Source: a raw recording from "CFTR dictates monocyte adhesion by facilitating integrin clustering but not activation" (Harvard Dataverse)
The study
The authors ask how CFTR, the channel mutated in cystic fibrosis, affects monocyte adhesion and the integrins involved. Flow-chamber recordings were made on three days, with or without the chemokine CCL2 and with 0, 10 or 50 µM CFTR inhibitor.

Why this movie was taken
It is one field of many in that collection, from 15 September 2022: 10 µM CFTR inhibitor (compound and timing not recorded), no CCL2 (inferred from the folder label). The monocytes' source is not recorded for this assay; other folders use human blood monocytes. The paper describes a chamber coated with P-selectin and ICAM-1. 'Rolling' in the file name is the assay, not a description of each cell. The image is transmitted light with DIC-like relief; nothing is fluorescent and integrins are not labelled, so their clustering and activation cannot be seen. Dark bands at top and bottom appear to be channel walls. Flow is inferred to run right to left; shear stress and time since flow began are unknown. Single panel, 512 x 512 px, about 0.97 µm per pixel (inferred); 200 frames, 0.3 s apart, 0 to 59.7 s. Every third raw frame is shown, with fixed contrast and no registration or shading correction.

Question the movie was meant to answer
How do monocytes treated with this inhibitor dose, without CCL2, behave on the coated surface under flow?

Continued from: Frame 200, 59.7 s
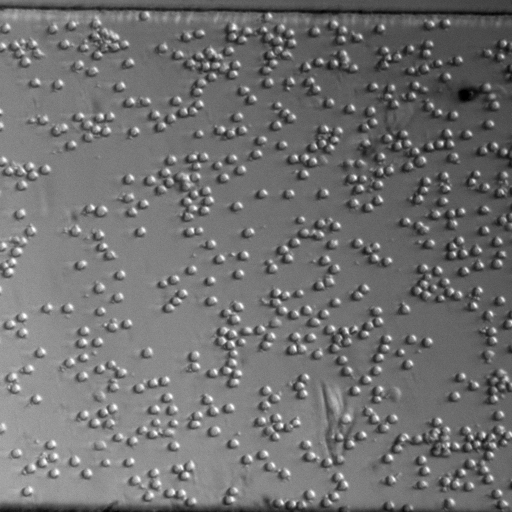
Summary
Monocytes in this chamber are held by bonds that form and break quickly enough to slow them without stopping them. PSGL-1 binding P-selectin is the likely pair, though neither is visible. From 0 to 59.7 s, most single cells stay round and roll downstream at about 1–4 µm/s, with an average speed that hardly changes. About 20–30 cells, round or irregular, are still at any moment, and about seventeen of those places stay occupied from start to end.

Clumps travel differently, in holds and jumps. They pass at about 20 µm/s by 9.3 s, hop and are caught again as slow rollers by 12.9 s, and sweep up resident rollers around 19.5 s. Near 29 s, one clump apparently moves at about 430 µm/s and is caught again. Stacked clumps run ahead while surface-bound members lag (37–39 s, 52–54 s), probably because upper cells take drag without bonds of their own. A flat clump creeps until 51.3 s, lets go, and is probably caught again about 75 µm downstream at 51.9 s. Cells crossing the fibre-like object keep to ordinary rolling speeds, so it does not trap them. In-focus cells rise by about a third, from roughly 370 to 500, but the still fraction stays near 7–8%, so cells accumulate without arrest spreading.

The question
This movie answers the descriptive question fairly clearly: at this inhibitor dose and without CCL2, most monocytes roll slowly and few arrest. Displacement between 0 and 5.4 s establishes rolling, and the same pattern persists through 59.7 s.

It does not show what CFTR inhibition does. Sparse arrest is expected without chemokine, and one field from the same day without inhibitor looks much the same: typical rolling near 2 µm/s, with 16–19 still cells among far fewer cells overall. Single fields at different cell densities cannot test the drug; replicate 0, 10 and 50 µM fields, with and without CCL2, are needed. The molecules are also unresolved. In neutrophils, P-selectin binding can itself activate β2 integrins, and ICAM-1 slows rolling on P-selectin (PMC9692129), so slow rolling here may already include weak integrin bonds. Shear and inhibitor timing are unknown.

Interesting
1. Clumps repeatedly release and are recaptured (29, 43–45, 51–53 s), while the average speed of the rollers stays steady, so a common flow pulse is an unlikely cause. Adhesion may be partly collective, with stacking adding drag and shared bonds delaying release; in neutrophils, breaking one load-bearing tether already makes a cell jump (PMC4928115). I am confident of the hold-and-jump motion, less sure of the cause. Faster, depth-resolved imaging at lower cell density, with P-selectin or PSGL-1 blocked, would test it.

2. Collisions both sweep away rollers (19.5 s) and leave new ones behind (42.3 s). Local cell counts may then misstate each cell's adhesion. I am fairly sure of the exchange, though individual identities are often lost. Sparse labelling and tracking, with L-selectin blocked or platelets removed, could separate collision from cell–cell bonding.

3. A stable minority stays fixed all minute while neighbours roll past. They could be arrested through integrins, held by dense selectin bonds, or damaged; a pale, fixed body beside the fibre keeps its outline throughout and may be cell remains. Viability dye, active-β2 staining, and β2 or ICAM-1 blockade in treated and untreated cells would help.

